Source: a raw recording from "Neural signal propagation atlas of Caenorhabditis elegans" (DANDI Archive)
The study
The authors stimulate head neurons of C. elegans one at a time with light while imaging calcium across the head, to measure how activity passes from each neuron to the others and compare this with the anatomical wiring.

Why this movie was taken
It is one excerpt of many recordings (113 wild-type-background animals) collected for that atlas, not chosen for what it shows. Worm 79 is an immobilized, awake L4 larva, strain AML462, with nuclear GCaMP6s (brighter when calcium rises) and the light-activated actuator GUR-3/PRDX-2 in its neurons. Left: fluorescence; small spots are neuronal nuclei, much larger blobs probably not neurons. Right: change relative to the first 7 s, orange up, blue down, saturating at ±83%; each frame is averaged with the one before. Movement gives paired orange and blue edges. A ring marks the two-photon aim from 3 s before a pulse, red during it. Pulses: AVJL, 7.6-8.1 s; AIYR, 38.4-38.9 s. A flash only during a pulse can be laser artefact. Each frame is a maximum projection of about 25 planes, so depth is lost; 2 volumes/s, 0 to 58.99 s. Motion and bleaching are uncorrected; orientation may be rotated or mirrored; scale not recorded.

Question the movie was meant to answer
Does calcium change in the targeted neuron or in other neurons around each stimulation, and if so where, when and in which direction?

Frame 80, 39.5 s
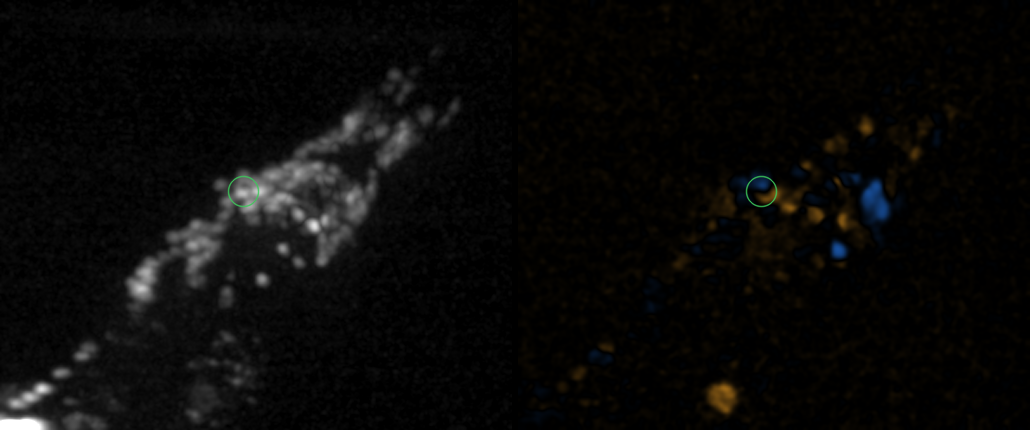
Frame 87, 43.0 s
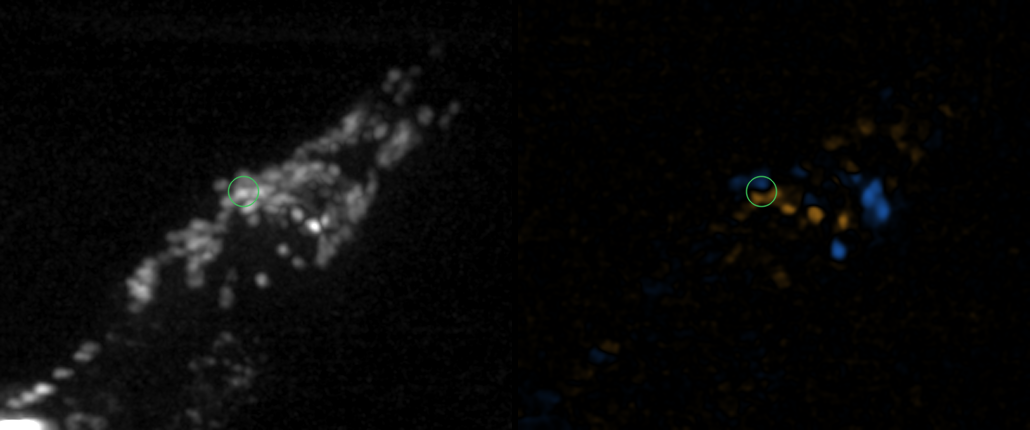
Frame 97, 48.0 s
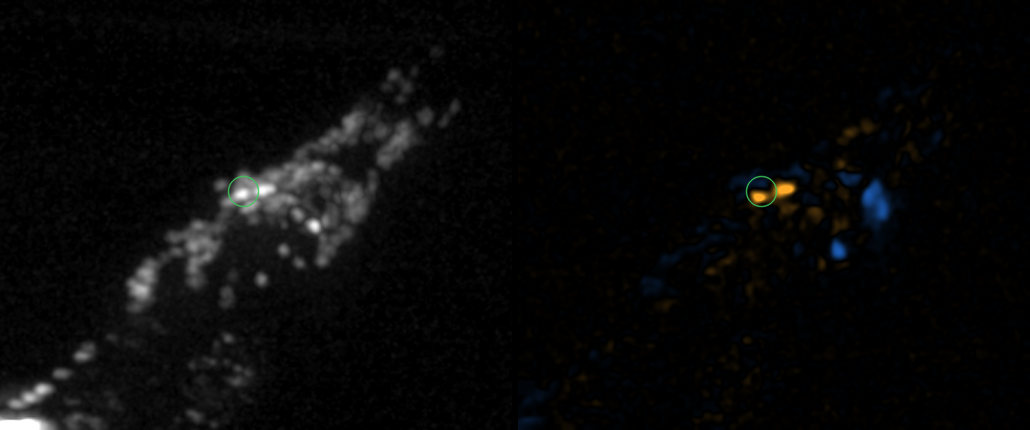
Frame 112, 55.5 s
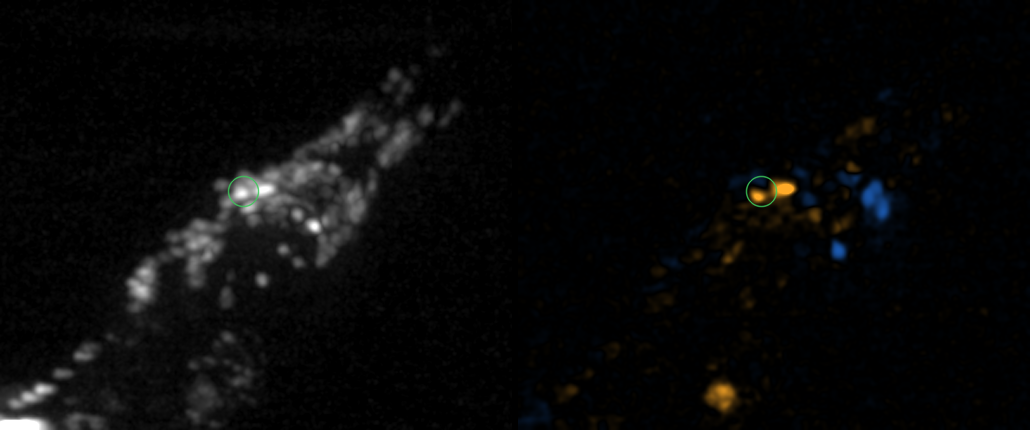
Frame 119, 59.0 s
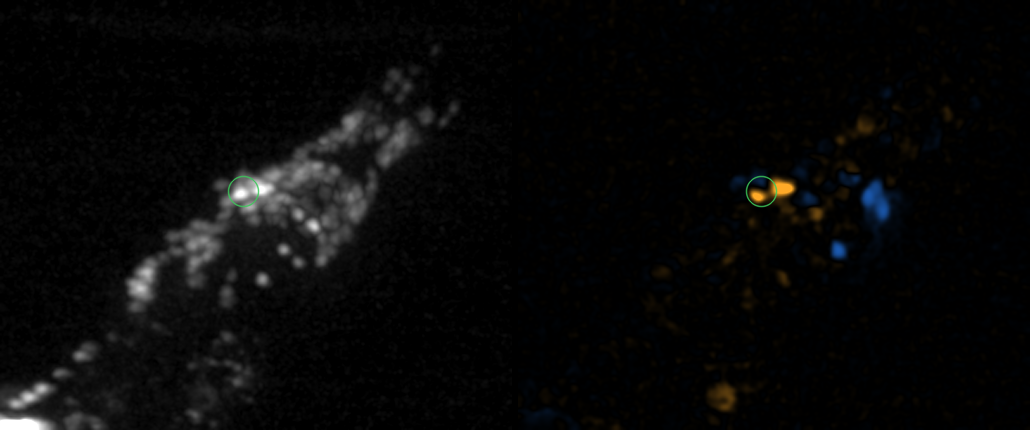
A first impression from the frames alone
Two adjacent neurons switch on about 1 s apart into a non-decaying high-calcium state, and the follower ends at least as high as the aimed cell. Seen: from 42 s the ring nucleus rises. Its neighbour follows about 1 s later, keeps climbing to about 50 s while the first eases, and both stay at about twice baseline or more to the end, some 20 s after a 0.5 s pulse. Established: at most aimed sites in this dataset a delayed, lasting rise follows light on GUR-3/PRDX-2, so the delay alone is ordinary. Inference: a follower that does not decay with the leader is not simply a weaker copy of it. It could have its own latching state, be coupled through gap junctions, or be a second cell caught by the light with more actuator. Identities are open in this crowded spot.

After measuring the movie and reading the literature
A neighbour follows the light-stimulated worm neuron
In one trial, a few seconds after a half-second light pulse aimed at the worm neuron AIYR, the nucleus at the aim brightened about twofold, a separate nucleus nearby did the same about two seconds later, and both stayed bright to the end of the clip; the cause was not tested, and ordinary signal spread, already reported for AIY, is the likeliest.

What cannot be tested here comes first. There is one AIYR trial, the follower has no name, depth is lost, and aiming at the follower alone is impossible with these movies. Cause and mechanism are therefore inferred.

What is seen: after the pulse aimed at AIYR (38.4-38.9 s), two neighbouring nuclei rise to about twice their earlier brightness and stay there to the end. They are two sources: their increases peak 17 raw pixels apart and begin at different times in different territories. A scan of 72 sites in this movie found only 4 lasting rises, and two are this pair. Half-rise is at 43.1 s in the ring and 45.3 s in the noseward neighbour, a lag of 2.2 s (95% interval 1.7-2.7; same in never-saturated pixels). The first reader's 1 s is too short.

The claim about height and decay is weaker. The brightest pixels are at the display ceiling; in unsaturated pixels the ends are close, 1.62 and 1.68. The leader eases by about 5% and the follower shows no trend. Since the leader hardly decays, a lasting follower needs no latch: one exponential filter of the leader explains 92% of the follower's variance, although the residual is still nearly twice noise.

Could projection, averaging or excerpting have made it? The projection could merge other nuclei into either blob and hides depth, so baselines and ratios are uncertain. It would not create two times of onset. Averaging with the previous frame affects only the right panel; timing came from the left. Excerpting hides the end of both plateaus and the other AIYR trials.

Direct light is the main rival (0.25). The follower is nearer in the plane to the AVJL aim (9 raw px) than to the AIYR aim (15), yet changed by only about 6% after the AVJL pulse. However, directly aimed sites also take seconds to rise, so timing does not exclude it. The paper reports a cell-sized spot.

Other movies: 5 of 9 other aims had a neighbour with a lasting rise, but only 2 of 9 show the clean order of aim first and neighbour 2 s or more later, and at 2 of 9 the neighbour led. Rises near aims were rare in placebo windows, 1 of 138 overlapping windows, so pure coincidence is unlikely (0.12).

The nearest paper I opened describes the same strain: AIYL stimulation evoked large AIML and AIMR responses without known direct synapses. What remains new is one trial's lag and plateau. I judge this a single, unidentified case of a known kind, with propagation at about 0.55.

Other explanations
(1) Direct light on the follower, about 0.25. For: directly aimed sites in these movies take 0.5-6.5 s to rise, so the follower's +5.6 s onset fits a directly lit cell; neighbours led the aimed site at 2 of 9 other aims; depths are lost. Against: the follower lies 15 raw px from the AIYR aim in the plane but 9 from the AVJL aim, and its change at 14-38 s after the AVJL pulse was only about 6%; the paper reports a cell-sized spot and no response at a 4 um z-offset. (2) Coincidence or shared network-state change, about 0.12. Against: placebo windows 1 of 138 (overlapping, so far fewer independent ones). This does not exclude a state change triggered by the light. (3) Own latching state in the follower, about 0.05: not needed, untestable while the leader stays high. (4) One nucleus split by projection, blur or movement, about 0.03: separate peaks, different times, no drift. Gap-junction coupling (for example AIYL) is one route of the preferred explanation, not separable here.

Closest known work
PMC11228852 (TWISP, opened), nearest: same strain and method; stimulating AIYL gave large responses in AIYL, AIMR and AIML (Fig. 8) with no known direct synapses from AIY to AIM. Same: an AIY stimulus followed by large responses in other cells. Differs: AIYL not AIYR; identities known there, unknown here. Left as new: a measured 2.2 s lag and a 20 s joint plateau in one AIYR trial; lag and plateau are not described in the text read and its figure was not seen. PMC10632145 (opened): general propagation, bilateral coupling and kernels. PMC8139836 (passages): persistent AIY ON states sustained by motor feedback; does not address a neighbour.

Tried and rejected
Drift or focus shift. Swap with the fading nucleus. Scan-order timing (lag exceeds volume time). Ranking plateaus from core pixels (display ceiling). First step scans missed the follower or merged the pair and gave window starts rather than onsets; my earlier statement that nearly all steps fall within 6 s of a pulse rested on them and is withdrawn; a check, which finds the follower, replaces them. My earlier AVJL control at 9-14 s was too early, since AVJL-evoked rises begin at 12-18 s; 14-38 s is used instead. My earlier count of 3 of 9 aims ignored order and is replaced. Searches for AIY coupling and bistability gave no direct match.

